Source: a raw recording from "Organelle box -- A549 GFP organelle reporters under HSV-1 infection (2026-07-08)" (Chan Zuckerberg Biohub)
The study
Live A549 human lung adenocarcinoma cells, each well carrying one GFP-tagged organelle marker, are left uninfected or infected with mCherry-tagged herpes simplex virus 1 (HSV-1) at MOI 3 and imaged on a spinning-disk confocal.

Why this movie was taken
It is one field of many in a systematic collection, not chosen for what it shows. Well B2 received virus; 32 infected fields (wells B2, C2) and 18 uninfected fields (A2, D2) share this marker. Top left: GFP-TOMM20, mitochondrial outer membrane, a maximum projection that may not span the whole cell depth. Top right: label-free phase, one plane. Bottom left: viral mCherry, which fills infected cells, one plane. Bottom right: Hoechst (DNA), one plane. Seven frames at 0, 3, 6, 9, 12, 15 and 18 h after virus was added; 0.351 µm per pixel. Fluorescence is shown at gamma 0.7 with fixed contrast; the brightest parts can saturate. Bleaching, drift and focus are uncorrected. Cells can move, divide or detach unseen between frames. Fields of one well may overlap and are not independent replicates.

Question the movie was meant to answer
Over 18 h after virus is added, what, if anything, changes in the mitochondrial marker, cell shape, nuclei and viral mCherry signal, and how does this compare with uninfected fields?

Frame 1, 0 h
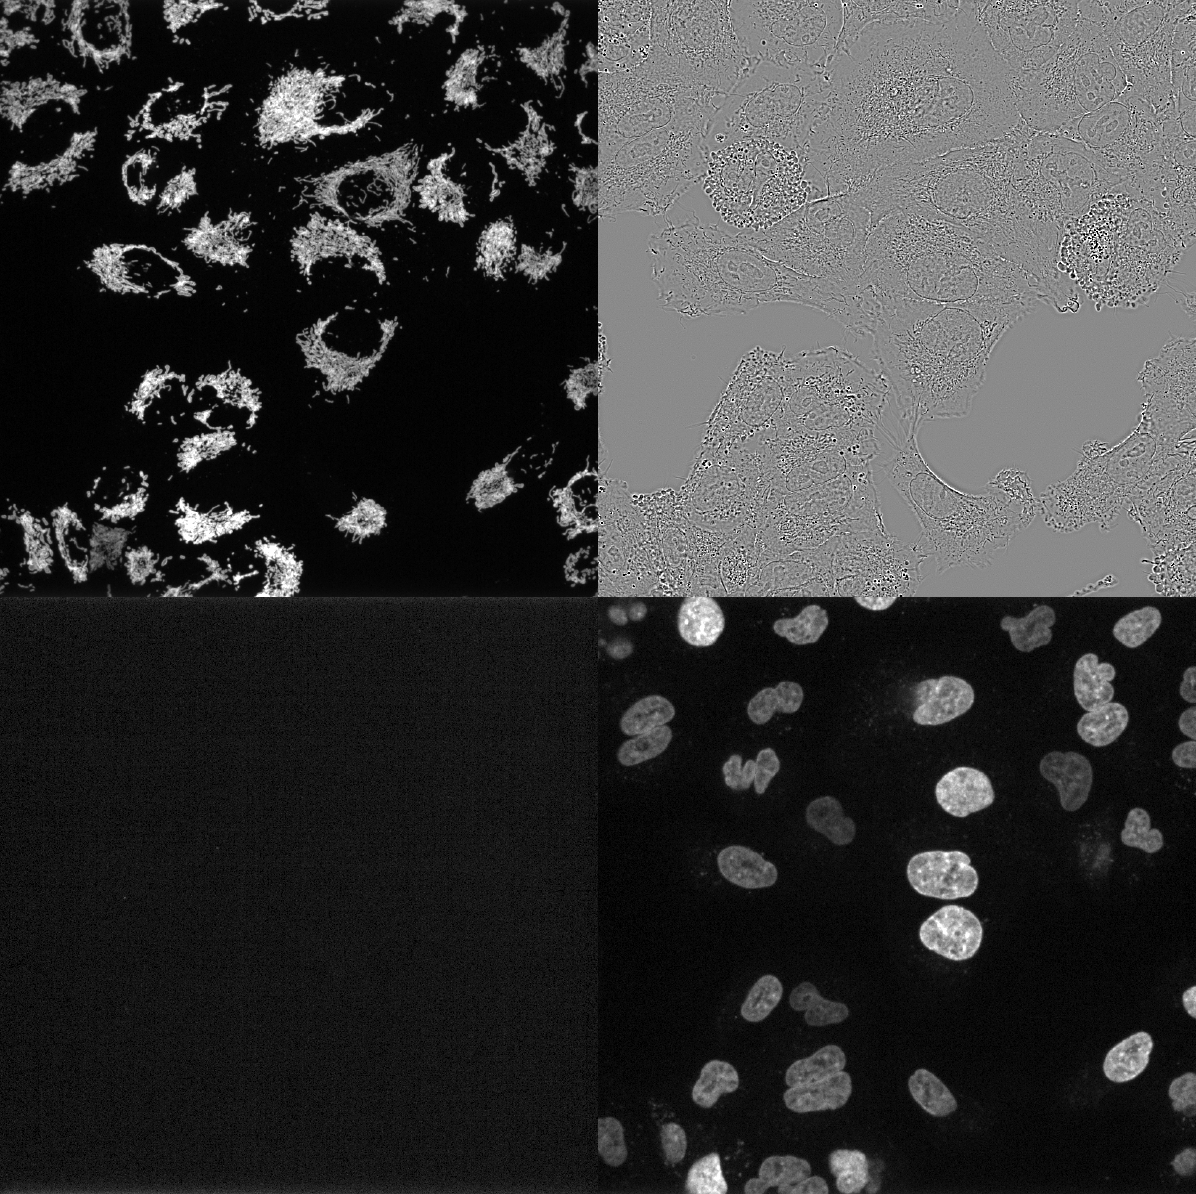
These A549 lung carcinoma cells are at the start of exposure to HSV-1 and look like a living, largely adherent culture with no detectable viral expression. GFP-TOMM20 sits in the mitochondrial outer membrane, where TOMM20 serves as an import receptor, so it outlines a network whose shape normally reflects fusion, fission and transport along microtubules. Mitochondria form dense tubules and short rods packed around or to one side of each nucleus, and one cell spreads long, fine filaments; brightness differs between cells, probably through unequal reporter expression.

The cells lie flat in islands with cell-free gaps, though two are crowded with phase-dense granules or vesicles, so some heterogeneity or stress precedes any viral effect. Hoechst shows mostly intact nuclei with textured chromatin, many of them indented or lobed, and a few larger and brighter, perhaps from higher DNA content.

From other work, HSV-1 capsids travel along microtubules to nuclear pores and release DNA into the nucleus, where viral genes are expressed in a cascade and replication compartments displace host chromatin. The mCherry panel is at background, as expected before new viral protein accumulates, so it cannot yet tell which cells will become infected. The experiment asks whether mitochondria, nuclei and cell shape change as that signal appears; uninfected fields are needed to attribute changes to virus.

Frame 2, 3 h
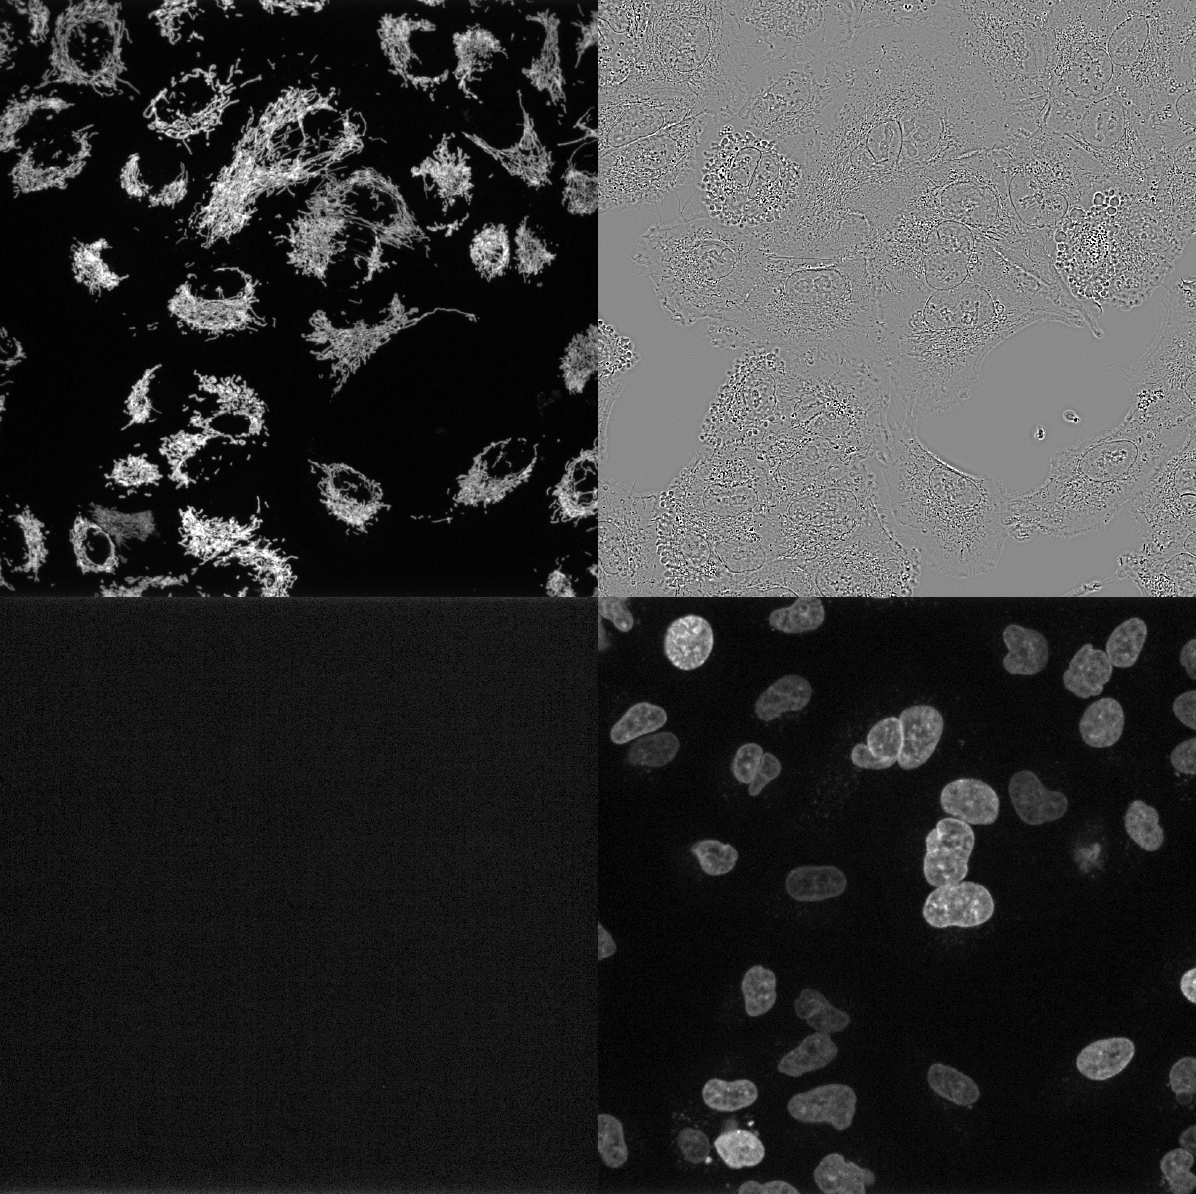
The cells are still remodelling and moving as adherent cells do, with no detectable viral protein yet. The mCherry panel stays at background. In other work, HSV-1 immediate-early protein ICP4 is already detectable at 2 h in several cell types (PMC13011426), so infection may be under way below detection, but this movie cannot show it.

Several cells have spread their mitochondria. In the upper central cell, a compact TOMM20 mass has opened into long, roughly parallel filaments. A cell bordering the gap has changed from a perinuclear crescent to a fan, with one thin strand running into a narrow protrusion. Microtubule transport during spreading and migration probably explains this, perhaps with some fusion; no general fragmentation or collapse around nuclei is evident. One of three uninfected fields shows a similar opening of its network, so this need not be viral.

Nuclei have shifted with their cells but keep textured chromatin without obvious displacement to the rim. One of the two granular cells now has larger vesicles or blebs at its edge, continuing a stress that predates viral signal. The cells still cover about 78% of the field, as at 0 h, whereas the three uninfected fields each gained 7–10 points; this could be the first sign of arrested spreading, but starting densities differ.

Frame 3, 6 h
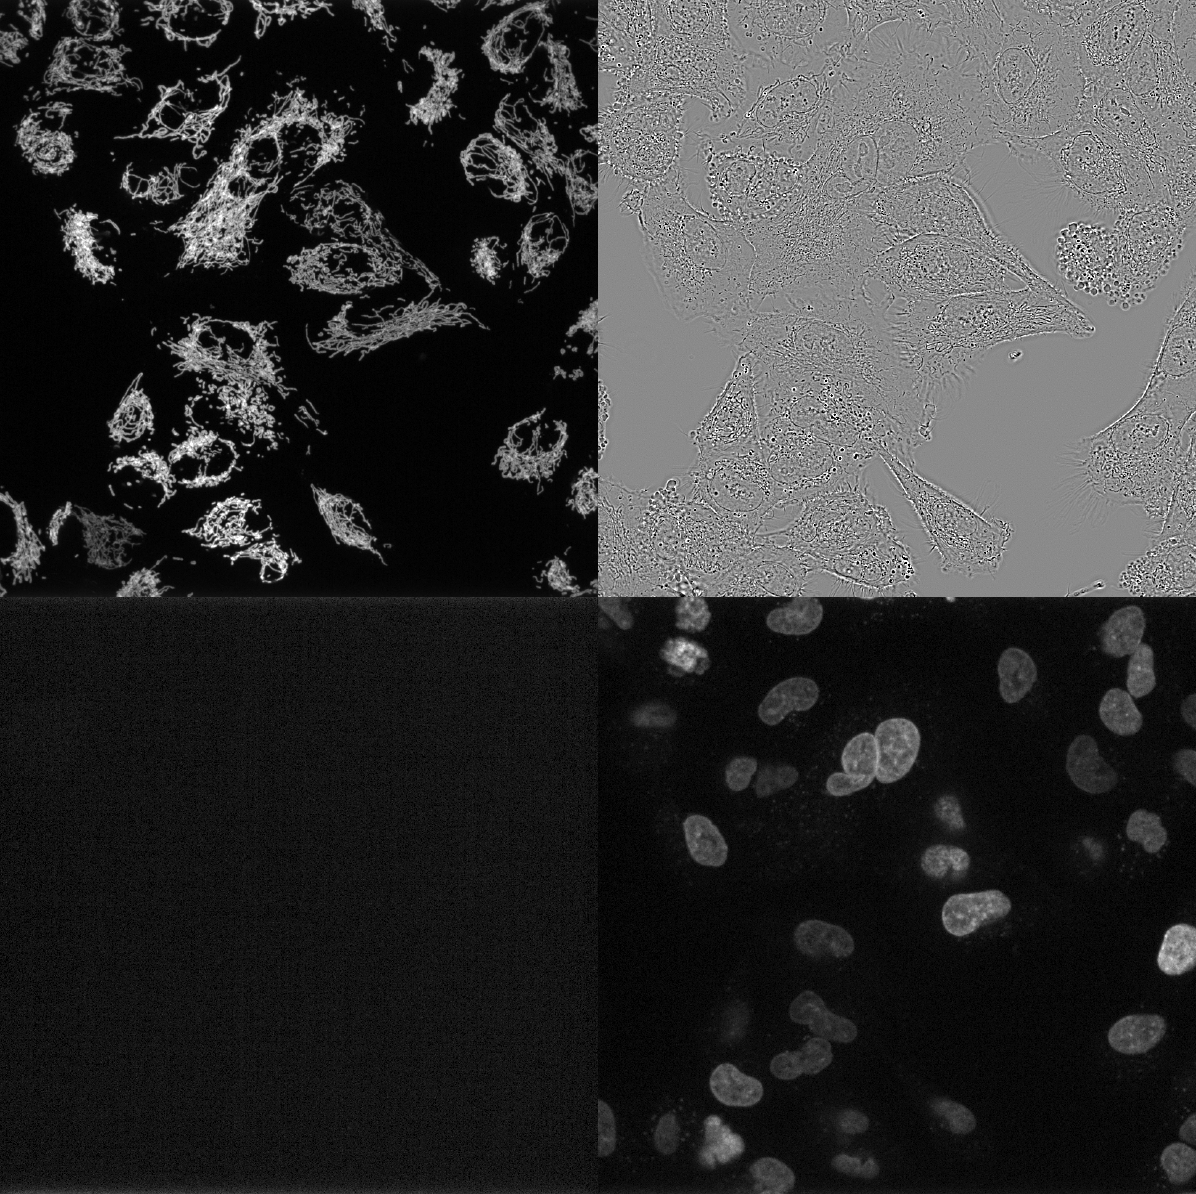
The cells are now pulling in their edges, still without detectable viral protein. Around the central gap, broad, smooth margins have become narrower bodies with thick ridges and fine, hair-like fibres, probably retraction fibres left at adhesion sites. The gap has also opened upward between the central island and its neighbours, so contraction or weaker adhesion is outpacing spreading there. Three uninfected fields imaged in the same way hold or gain cover by 6 h, which argues against imaging stress or crowding and favours an effect of virus exposure, although mCherry is still at background.

TOMM20 networks look looser and longer in many cells, with separate long tubules; in the spindle-shaped cells by the gap they run along the cell axis, as expected if microtubules guide them. Free mitochondrial ends are scarcer than at 0 h (about 7.6 against 9.3 per 35 µm of network), as in two other infected fields, while uninfected fields stay near 9–10. This fits net elongation or fusion, reported in HSV-1-infected U2OS cells (PMC9262197), though overlap in the projection can hide ends. One lower-left cell has short, curved pieces, but it had them before, so they are not new fragmentation.

Several nuclei look smaller, lobed or dim; those that are blurred may have risen out of the plane as cells thickened. Two are bright and lumpy, suggesting folding or condensation. The right-hand granular cell has become more compact, while the upper-left one looks flatter and less vesiculated.

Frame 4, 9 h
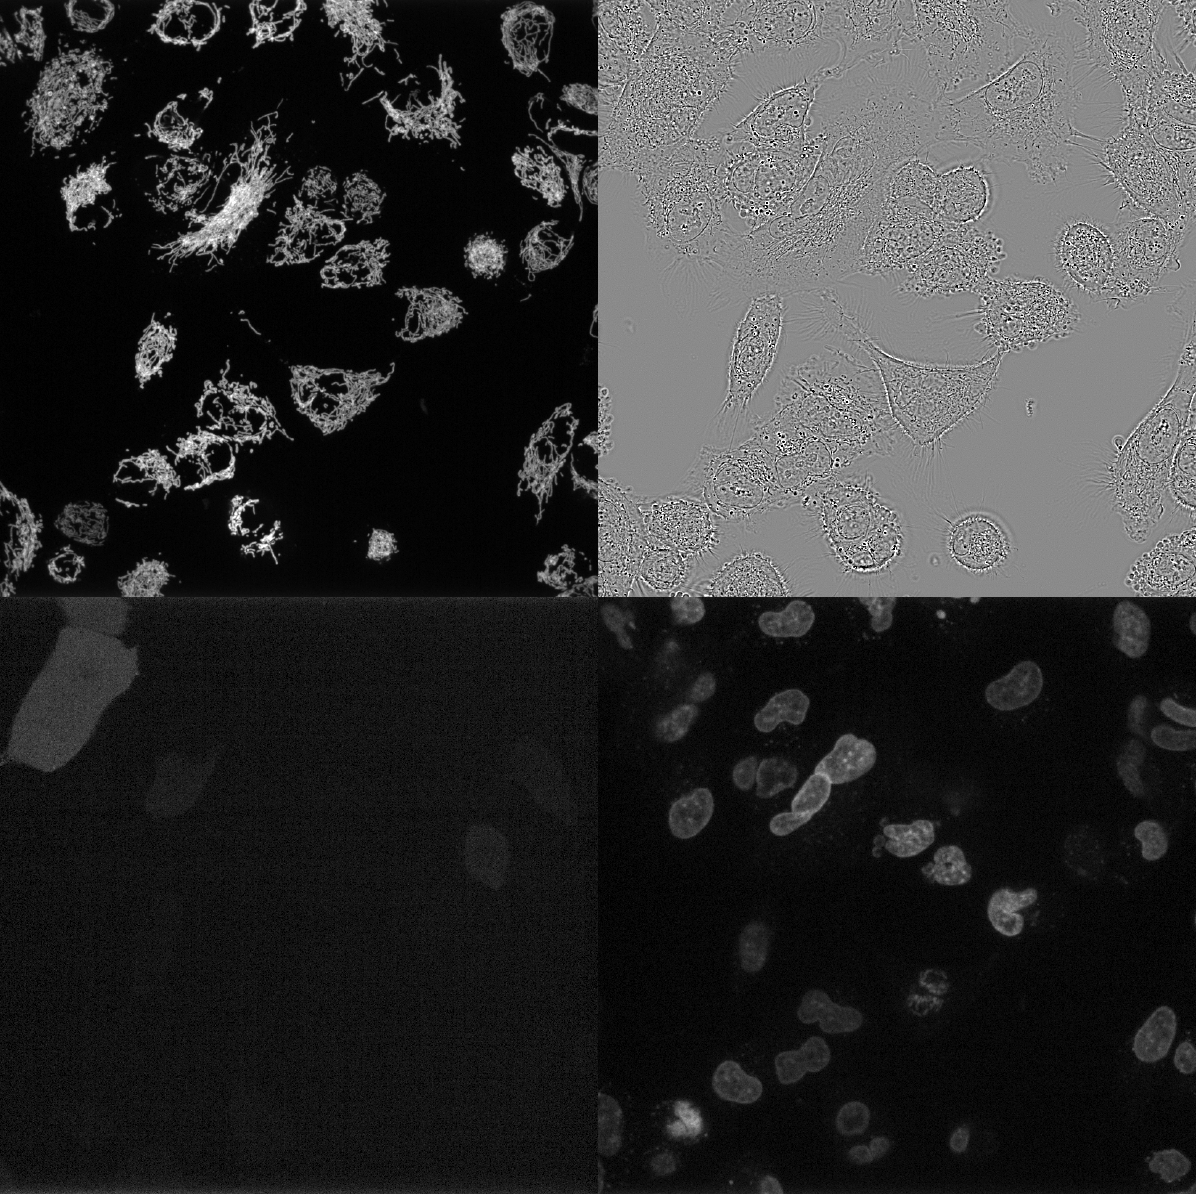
Viral gene expression has become detectable, but only in a few cells. mCherry fills a flat, spread cell at the upper left and part of its neighbour, and is faint in about three others, including both formerly granular cells. Differences in virus dose, entry time or host state probably stagger the onset.

Retraction has advanced well beyond these cells. Cell cover has dropped from about 77% to 64% of the field since 6 h, while three uninfected fields kept gaining ground. The spindle cell below the gap is now a small sphere with its TOMM20 network packed inside, and the central cells have shortened, blebbed and left fibres behind, all without detectable mCherry. The brightest mCherry cell remains flat. Rounding therefore does not track reporter level; because unexposed cells do not do this, infection below detection or a response to virus exposure is likelier than general stress.

Mitochondria remain largely tubular, though the brightest mCherry cell has many short, scattered elements, and one large central cell has drawn its filaments into a dense bundle. Central nuclei are more lobed, with DNA specks beside them, but uninfected cells have lobed nuclei and small satellite bodies too. The triangular cell, still mCherry-negative, holds two facing, patchy DNA masses, each about 8–12 µm across. It may be finishing mitosis with re-forming nuclei, or be a binucleate or deeply lobed cell cut off-centre; viral chromatin rearrangement is a weaker explanation.

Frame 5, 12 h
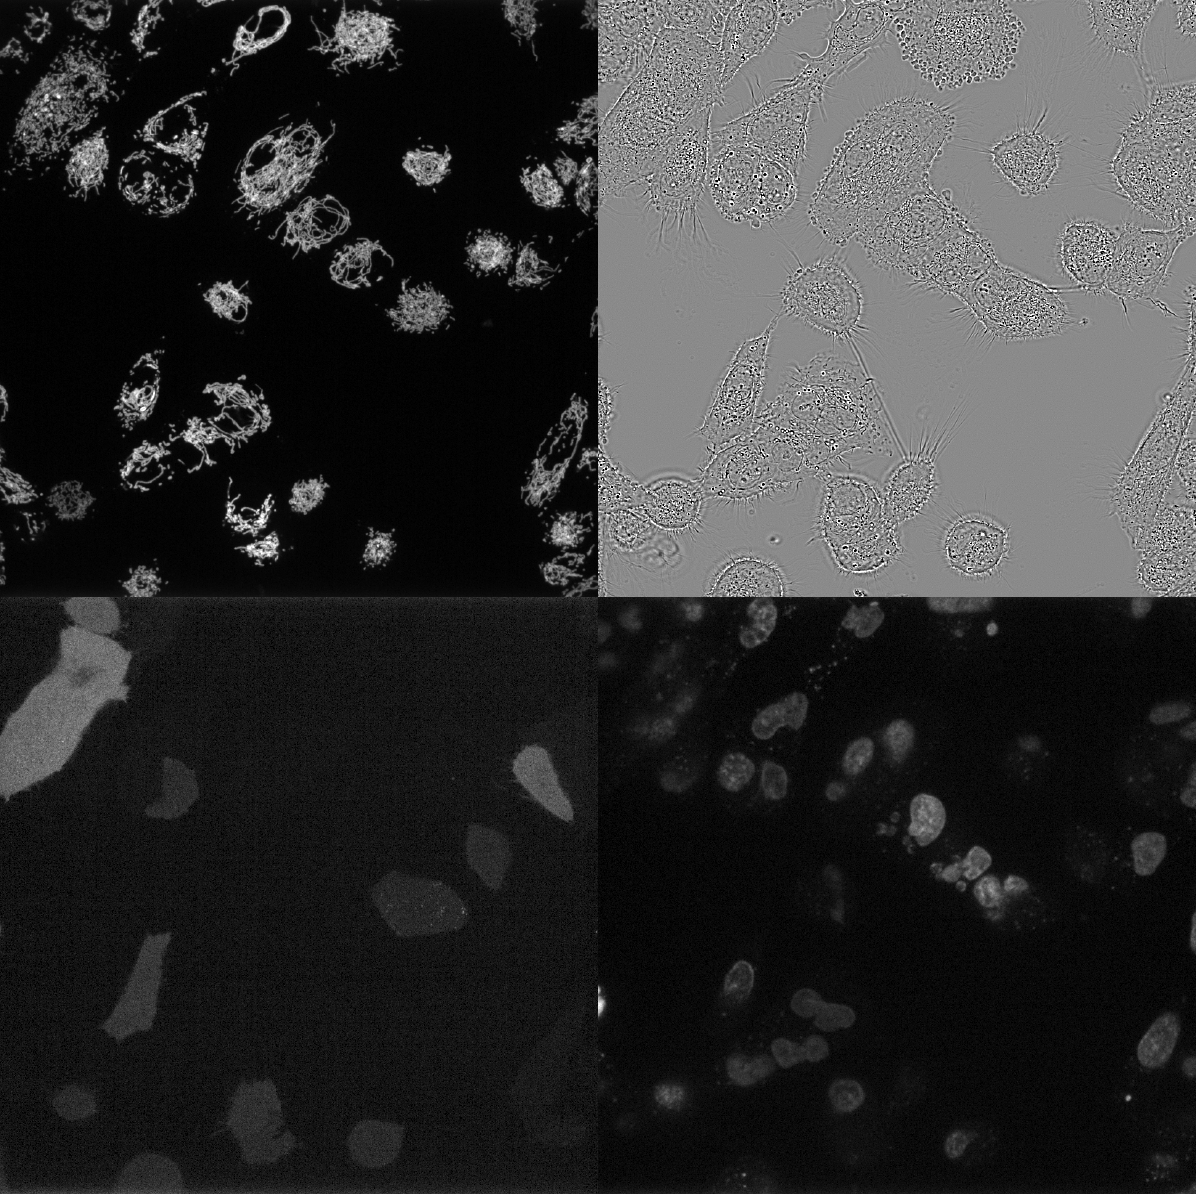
Viral gene expression has spread to more cells and strengthened in the first positive ones; mCherry is now clear in roughly ten. The sphere and the right-most cell of the central chain had rounded or retracted before their mCherry appeared, which favours infection below detection as one cause of early retraction. The fan-shaped cell near the gap has also shrunk to a compact body with retraction fibres, but lacks mCherry, so the reporter still does not explain every case.

Mitochondria now differ between neighbours. In the chain, the mCherry-positive end cell has changed from a tubular network to dense short pieces, while three negative cells keep long tubules looping around their nuclei. The mCherry-positive spindle also has fragments and bright, ring-like elements. Infection probably shifts the balance toward fission or swelling, though rounding could contribute. The spindle's nucleus also begins to show a brighter Hoechst edge around a dimmer centre, a possible start of chromatin displacement, while most other nuclei are too blurred to judge.

The triangular cell has most probably divided. In its place are two smaller, compact, mCherry-negative cells on either side of its former position, joined by a long thin strand, and its neighbours are all still present. Its paired DNA masses at 9 h support this, although the division itself fell between frames. Small DNA bodies persist beside the central nuclei; since uninfected cells carry them too, they are not by themselves a viral sign.

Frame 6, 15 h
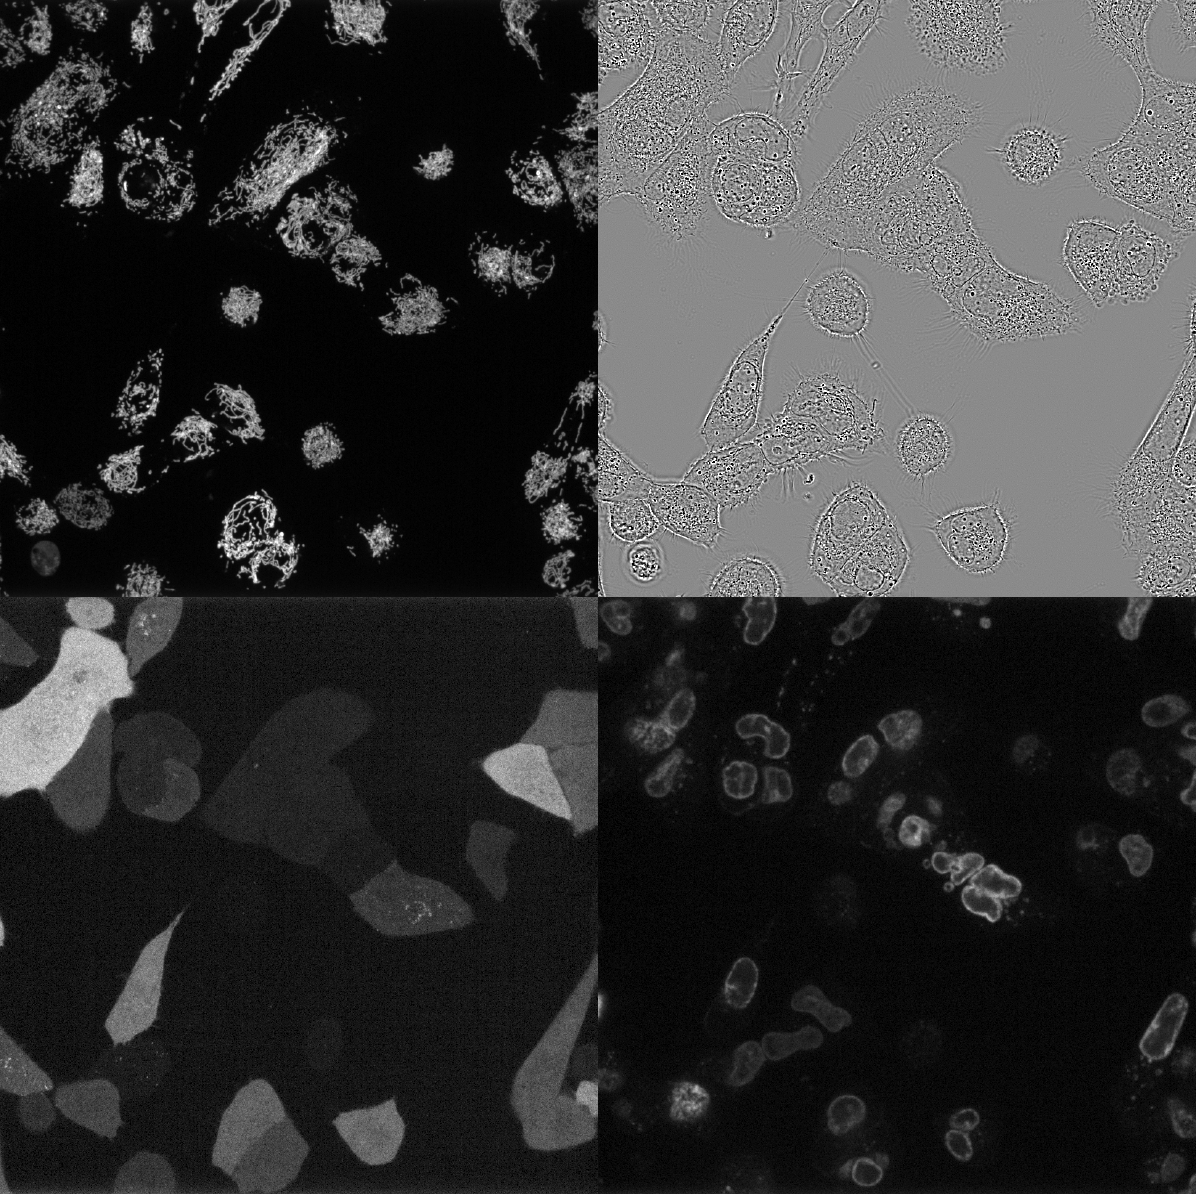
Infected cells are now reorganising their nuclei. In many of them Hoechst has changed from textured chromatin to a bright rim around a dimmer centre, clearly in the end cell of the central chain, a cell at the right edge and the mCherry-positive spindle, where a weak rim was already present at 12 h. About two-thirds of measurable nuclei are rimmed, against 13–29% by the same measure in three uninfected fields. This pattern fits the expansion of viral replication compartments that pushes host chromatin outward in other work (PMC6832731), although no viral DNA is labelled here.

Viral expression has broadened, with mCherry-positive area rising from about 15% to 36% of the field. The earliest cell is much brighter, and the chain cells negative at 12 h are faintly positive, so they were probably already infected then. The two strand-linked cells remain at or barely above background. The end cell's mCherry puncta, present at 12 h, are now larger and clustered, perhaps viral assemblies or aggregates.

Mitochondria are somewhat shorter in the largest chain cell, with free ends rising from about 7 to 10 per 35 µm, but the cell stays largely tubular. It has spread into a tail, so rounding is not required. The spindle's network is now mostly pieces. One strongly positive cell in the bottom pair keeps long tubules, so fragmentation does not simply follow reporter level. A small rounded body beside the lower-left cells shows diffuse TOMM20 signal and is probably dying, but it has no clear mCherry in this plane.

